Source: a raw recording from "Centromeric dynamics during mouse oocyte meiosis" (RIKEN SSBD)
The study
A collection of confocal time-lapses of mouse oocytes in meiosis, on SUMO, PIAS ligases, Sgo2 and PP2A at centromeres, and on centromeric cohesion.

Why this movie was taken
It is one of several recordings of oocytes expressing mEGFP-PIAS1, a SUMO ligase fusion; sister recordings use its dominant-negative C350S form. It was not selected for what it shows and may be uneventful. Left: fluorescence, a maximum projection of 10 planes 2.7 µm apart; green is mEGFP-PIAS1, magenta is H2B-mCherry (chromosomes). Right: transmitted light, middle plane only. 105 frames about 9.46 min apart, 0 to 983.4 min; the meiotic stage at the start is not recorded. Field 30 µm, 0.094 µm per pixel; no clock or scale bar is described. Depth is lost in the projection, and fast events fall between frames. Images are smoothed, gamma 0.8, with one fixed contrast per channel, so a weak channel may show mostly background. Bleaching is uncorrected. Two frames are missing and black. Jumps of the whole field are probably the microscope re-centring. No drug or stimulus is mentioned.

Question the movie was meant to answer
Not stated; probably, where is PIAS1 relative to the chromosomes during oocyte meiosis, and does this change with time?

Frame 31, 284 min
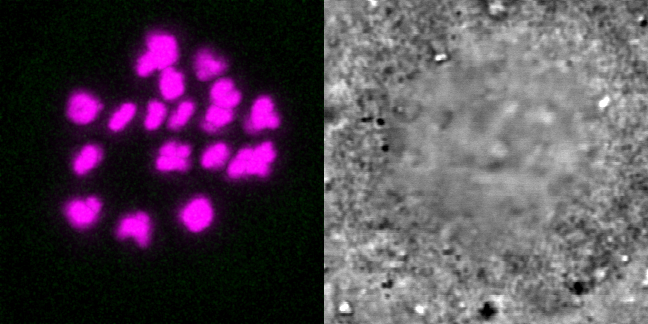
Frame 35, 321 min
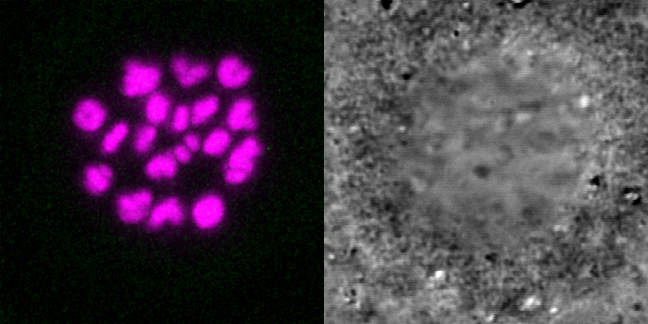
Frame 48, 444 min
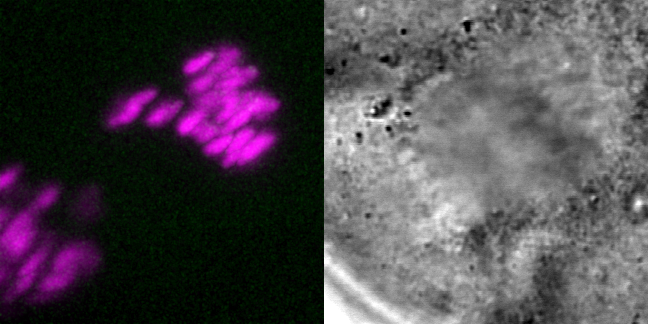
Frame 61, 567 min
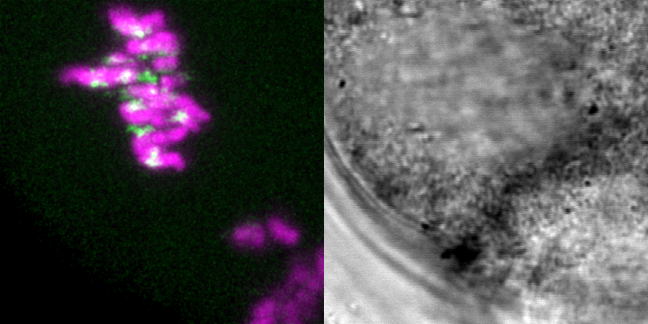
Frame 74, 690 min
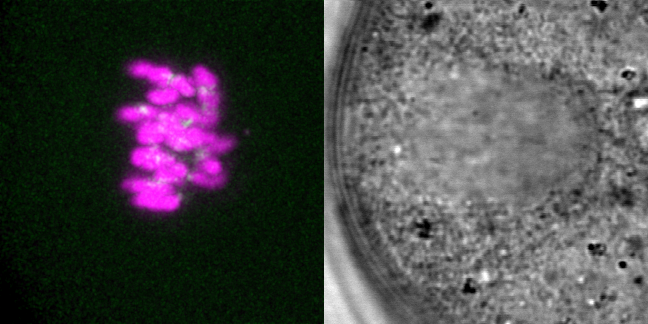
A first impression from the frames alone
After anaphase I, PIAS1 forms bars and patches between chromosomes, many with little H2B. At 530–567 min much of the mEGFP-PIAS1 signal lies beside or between dyads rather than on H2B-mCherry. At 558 min several patches are elongated in the same direction as the dyads. Cytoplasmic PIAS1 changes little, so this is recruitment. In worm oocytes, SUMO and the PIAS protein form a complex around chromosomes. Candidates here are kinetochore fibres, a mouse counterpart of that complex, or stretched pericentromeric DNA with too few nucleosomes to see. Projection could shift apparent overlap, but the repeated alignment with the spindle axis makes this worth testing.

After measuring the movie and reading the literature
PIAS1 bars between egg chromosomes, mostly histone-bearing
In one dividing mouse egg the tagged SUMO ligase PIAS1 forms bars along the chromosomes' common direction for under an hour after the first division; most of it still lies on histone-bearing material, and a sister egg with no division seen shows what look like pulled-out, histone-poor threads.

What cannot be tested here comes first: no single planes, centromere, satellite or tubulin marker, or endogenous PIAS1, so cause and identity stay open, and the projection could have produced part of the finding. 

The bars are real in this one oocyte (L13), but 'many with little H2B' is too strong. PIAS1 is scarcely enriched on bivalents, builds up on the retained chromosomes after anaphase I (about 444 min) and peaks near 530 min, while cytoplasm hardly changes. At 530-567 min 51 of 94 patches are elongated and 43 of those 51 lie within 30 degrees of the dyads' direction, though patches on long dyads would align anyway and the same dyads recur across frames. Only 16 of 94 patches have low mean H2B. By intensity, the share over very dim H2B rises from near 0 to about 13% (33% with a looser cutoff) and is back to a few per cent at 577 min. Five of seven hand-picked bars lie on an H2B ridge; two do not. Green does not leak into red, but the channels correlate best at a 6-8 pixel shift in exactly the three frames with most low-H2B signal, so motion is not excluded.

Sister movies help. L1 shows no anaphase in the frames viewed, yet PIAS1 accumulates on its bivalents from about 480 min and later lies on two long threads in clear cytoplasm. All four redrawn profiles of those threads show faint H2B, and one thread ends in an H2B bead about 5-7 um from the mass. That fits pulled chromatin better than bare microtubules. L6, also with no anaphase seen, has short tufts. L4 divides and gains PIAS1 spots without clear bars by eye. Enrichment is seen in 3 of 3 other wild-type movies, weak in L6, and 0 of 2 C350S movies; expression is not matched.

The best reading, about 55%, is PIAS1 on centromere-side chromatin that is drawn out as dyads scatter and re-align. Projection or motion of unstretched spots is the main rival, about 28%. A worm-like ring complex is unlikely: it sits at the mid-bivalent in metaphase I, where L13 shows almost nothing.

The probable source, Ding et al. 2018, could not be opened; a later paper says it found SUMO and PIAS necessary for pericentromeric cohesin maintenance after anaphase I. The nearest paper opened shows stretched satellite DNA after ATRX loss in mouse zygotes. What is left as new is live PIAS1 on H2B-poor threads, without division in L1, possibly caused by overexpression. Single planes with CREST, satellite FISH and endogenous PIAS1 would settle it.

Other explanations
1) Projection of unstretched centromeric PIAS1 on moving dyads (10 planes 2.7 um apart), with possible motion between channels: about 28%. For: the low-H2B share peaks exactly at f58-60, when dyads are scattered and the cross-correlation is offset; patches on long dyads would align anyway. Against: threads in L1 lie in clear cytoplasm (but that is another oocyte). 
2) PIAS1 on kinetochore fibres or spindle microtubules: about 7%. For: alignment; PIAS1 lights up the midzone/midbody disc; 2 of 7 bars lack an H2B peak. Against: H2B ridges, terminal H2B bead in L1, no signal filling the spindle. 
3) Mouse counterpart of the worm SUMO/PIAS ring complex: about 4%. The worm complex sits at the mid-bivalent in metaphase I, where L13 shows almost no PIAS1; L6 signal is at bivalent ends. 
4) Ultrafine DNA threads of PICH/topoisomerase type: about 6%. For: fine beaded threads. Against: such bridges classically lack histones (general knowledge), and faint H2B is present. 
'Caused by anaphase I' is not required: L1 rises from 2.9 (f48) to about 10 (f57-60) with no anaphase seen; n = 1.

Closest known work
Nearest opened: PMC2944790 (keyword passages): ATRX-depleted zygotes show excessive stretching of satellite DNA, with CREST-bearing fragments detached. Same: drawn-out mouse pericentromere. Different: fixed zygotes, depletion, no PIAS1. Left as new: live PIAS1 on H2B-poor threads in oocytes (2 long threads in L1, short tufts in L6), and accumulation without anaphase. 
PMC12436617 (keyword passages): cites Ding 2018 for SUMO/PIAS in post-anaphase I pericentromeric cohesin maintenance; nothing on bars or threads in those passages. 
PMC5222697 (keyword passages): worm SUMO/GEI-17 ring complex at the mid-bivalent; same protein family, different place. 
PMC9194678 (keyword passages): SUMO at pericentromeric heterochromatin of maturing mouse oocytes; no PIAS1 threads. 
PMC8013787 (opened; no SUMO discussion returned). 
PMC4207608 (abstract only): heterochromatic threads between achiasmate homologs in fly oocytes.

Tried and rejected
Bleed-through: negligible. Fixed channel offset: none; motion at f58-60 not excluded. Cytoplasmic rise as the cause: no. Stripe-axis alignment in L1: uninformative, because chromosome stripe coherence is low; most later frames show no alignment. Bead detection in L1 also picked up parts of the displaced chromosome and lists only six peaks per frame, so the bead is absent from the list in f77, 78, 82 and 84. The first L1 f79 profile was contaminated by neighbouring chromatin and was redrawn. Bars and threads were hand-picked. The earlier count of 100 patches was an addition error: it is 94. Display scaling is per movie, so levels are not compared between movies, and the bright-disc bleed-through bound in L4 does not transfer exactly. The polar-body side was not measured.

